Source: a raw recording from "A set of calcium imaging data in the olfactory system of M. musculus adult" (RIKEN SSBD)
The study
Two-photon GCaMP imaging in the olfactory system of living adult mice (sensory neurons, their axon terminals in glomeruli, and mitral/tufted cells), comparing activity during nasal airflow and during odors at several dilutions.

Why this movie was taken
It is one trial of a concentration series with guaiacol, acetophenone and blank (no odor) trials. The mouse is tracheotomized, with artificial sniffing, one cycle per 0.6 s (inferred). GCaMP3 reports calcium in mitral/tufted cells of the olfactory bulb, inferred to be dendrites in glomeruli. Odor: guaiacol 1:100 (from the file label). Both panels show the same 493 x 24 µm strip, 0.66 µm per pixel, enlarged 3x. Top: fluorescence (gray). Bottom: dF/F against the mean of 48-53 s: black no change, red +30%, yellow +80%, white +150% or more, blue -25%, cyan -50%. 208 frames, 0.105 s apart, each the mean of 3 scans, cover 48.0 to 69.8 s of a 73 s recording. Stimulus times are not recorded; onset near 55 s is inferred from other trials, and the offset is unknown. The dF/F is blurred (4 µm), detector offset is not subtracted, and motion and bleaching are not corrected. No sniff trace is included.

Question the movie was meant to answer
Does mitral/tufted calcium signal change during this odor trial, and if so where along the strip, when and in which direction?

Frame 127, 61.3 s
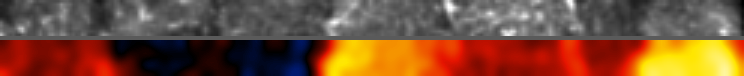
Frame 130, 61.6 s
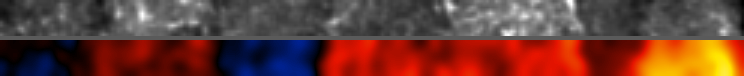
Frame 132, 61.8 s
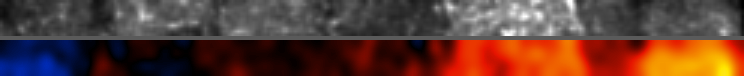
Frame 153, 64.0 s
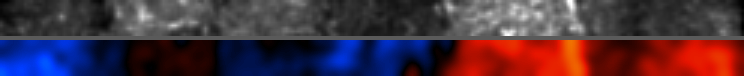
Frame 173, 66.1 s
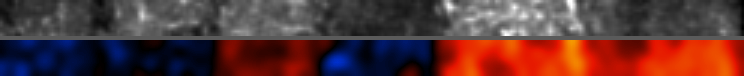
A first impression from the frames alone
Glomeruli excited by guaiacol fall below baseline and nearly lose the airflow rhythm while neighbours keep cycling. Seen: from about 62.1 s the left end lies 15-19% and the fourth 3-10% below their means, each with less than a quarter of its pre-odor rhythm, while the third regains its full swing. The left end's rhythm returns near 65.4 s and is almost complete by 69.8 s; the fourth still swings only about half as much as before. Inference: odor use may leave these sensory neurons less responsive to airflow itself (shared transduction adaptation), or leave presynaptic or postsynaptic inhibition. The rhythm gives a built-in probe of gain: loss of both mean and swing suggests weakened input rather than a simple baseline offset. Recovery times differ between glomeruli although both were strongly driven.

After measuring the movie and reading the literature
After odor, some glomeruli briefly stop following airflow
In one mouse, some of the smell-processing units strongly excited by an odor nearly stopped following the rhythm of air through the nose for several seconds after it ended (6 of 10 strongly excited cases), while other units in the same images kept the rhythm.

The cause is untested: these movies contain no sensory-neuron signal, guaiacol 1:100 was opened once, and the likely source paper could not be read. What follows is one mouse, one strip and five trials.

With artificial sniffing, mitral/tufted glomeruli pulse with each airflow cycle even without odor. After guaiacol 1:100, two that had been excited become dim and nearly stop pulsing. At 63 s the left end swings at 0.13 and the fourth at 0.21 of pre-odor size, while the third is at 0.97 in the same frames. A small rhythm remains. The left end recovers to 0.79; the fourth reaches only 0.48 by the end. The reader's smaller drops in brightness fit the movie's own colour scale; the rhythm loss hardly depends on scaling.

Of 30 glomerulus-trials, 10 were strongly excited (mean above +50%). Six of these then fell below a quarter of their rhythm, in three glomeruli and three of the four odor trials. None of six did so after the blank, nor at 63 s after guaiacol 1:8100. But four of ten kept their rhythm, and two cases lost it after being inhibited, not excited, by acetophenone. Odor response overall does not predict the outcome (rho -0.08). Excitation is therefore neither sufficient nor necessary. The fifth glomerulus loses rhythm after acetophenone (0.13-0.21) and keeps 0.82 after guaiacol, although it is then brighter and its swing relative to that brightness is 0.51.

Each frame averages three scans (0.105 s), still nearly six samples per sniff, and other glomeruli pulse in the same frames, so averaging cannot make a local loss. The strip is narrow and axial focus is unmeasured, but lateral shifts in three patches were at most 0.3 px. The excerpt ends before full recovery, limiting recovery times.

The reader took loss of mean and swing as two signs of weak input. They recover together (r 0.92-0.99 in the strongly affected cases), as one loss of airflow drive seen through a slow indicator would give (inference). Sensory-neuron adaptation is the leading account at about 45%; bulbar inhibition, favoured by the third glomerulus's release and rebound and the left end's long silence, stands at about 35%.

The nearest paper opened, PMC4585128, shows reduced glomerular odor responses after prolonged odor and places the change in sensory neurons. What is left as new is the sniff-by-sniff loss of the airflow response itself, in some glomeruli and not others. The file label suggests the source plots this trial, so the effect may be visible there.

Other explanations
1. Bulbar inhibition, lateral or presynaptic: about 35%. For: C is suppressed during guaiacol (swing about a third) and recovers at offset; E steps up at about 61.8 s as A and D fall; C rebounds after acetophenone while A, D and E are low; A's long silence under acetophenone. Against: residual phase barely changes in guaiacol A; but D shifts 13-37 degrees after acetophenone in most windows, so phase does not exclude it.
2. Lingering odor acting as an inhibitor: about 10%. For: F and E stay at +121-163% and +45-63% for 8 s after guaiacol. Against: the affected glomeruli are excited by the same odor until offset.
3. Indicator nonlinearity at low calcium as sole cause: about 5%. It may exaggerate the loss. Relative to current brightness A is still 0.20 and D 0.25; A is not at its floor, since it reaches about -70% with acetophenone.
4. Motion, focus, bleaching, clipping, averaging: about 5%. Shifts at most 0.3 display px in three patches, which do not include D; axial focus cannot be measured directly. Image correlation in A falls to 0.89 while it is dim, then returns to 0.985.
5. Airflow stopped: under 1%; B, C, E and F keep cycling.

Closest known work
Nearest opened: PMC4585128 (opened). Same: GCaMP2 glomerular signals (M/T and some juxtaglomerular cells) weaken after odor, attributed to OSN adaptation because nerve-stimulation responses are unchanged. Differs: tests odor pulses after 30 s exposure, with recovery over minutes. Left as new: the response to airflow alone, followed sniff by sniff in the seconds after odor, lost in some glomeruli and kept in neighbours.
PMC8059884 (opened): M/T suppression nearly always accompanied by reduced glutamate input; OSN adaptation and receptor inhibition are listed as possible causes. Its suppression window ends 0.5 s after offset.
PMC7378796 (opened): OSNs and M/T cells lock to sniffing without odor; no passage returned on post-odor loss.
PMC7073388 (opened): postsynaptic respiration-locked fluctuations differ between glomeruli and are argued to arise in the bulb; favours the bulbar rival.
PMC8474650 (opened): bulb contributes to adaptation over repeated odors; also favours the bulbar rival.
PMC3610170 (opened), PMC7335155 (opened), PMC8127944 and PMC4672005 (opened): no matching result in the passages returned.
PMC3761593 ('odor afterimage') and PMC6666444 could not be opened; they could anticipate this.

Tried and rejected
Tested and rejected: drift, repeated frames, clipping, saturation; gamma choice (ratios change little); 'A has reached its fluorescence floor' (lower with acetophenone); 'excitation alone suffices' (4 of 10 keep rhythm); 'only adapting responses'; 'mean and swing are independent'.
Against the reading, kept in view: E is not a clean control in the main movie, since it brightens to +63% and its swing relative to current brightness is only 0.51. C, the rhythmic neighbour, was itself suppressed during odor. Blank A responded (mean +33%, peak +92%) and reads 0.78 at 63 s, so 'blank' may carry residual odor or a switching stimulus. Baselines differ between trials (A 0.20-0.37), so trial history may matter. D at 69.8 s has not recovered.
Not possible: OSN recording, guaiacol 1:100 repeat, sniff trace, intermediate dilutions. No literature searches left.

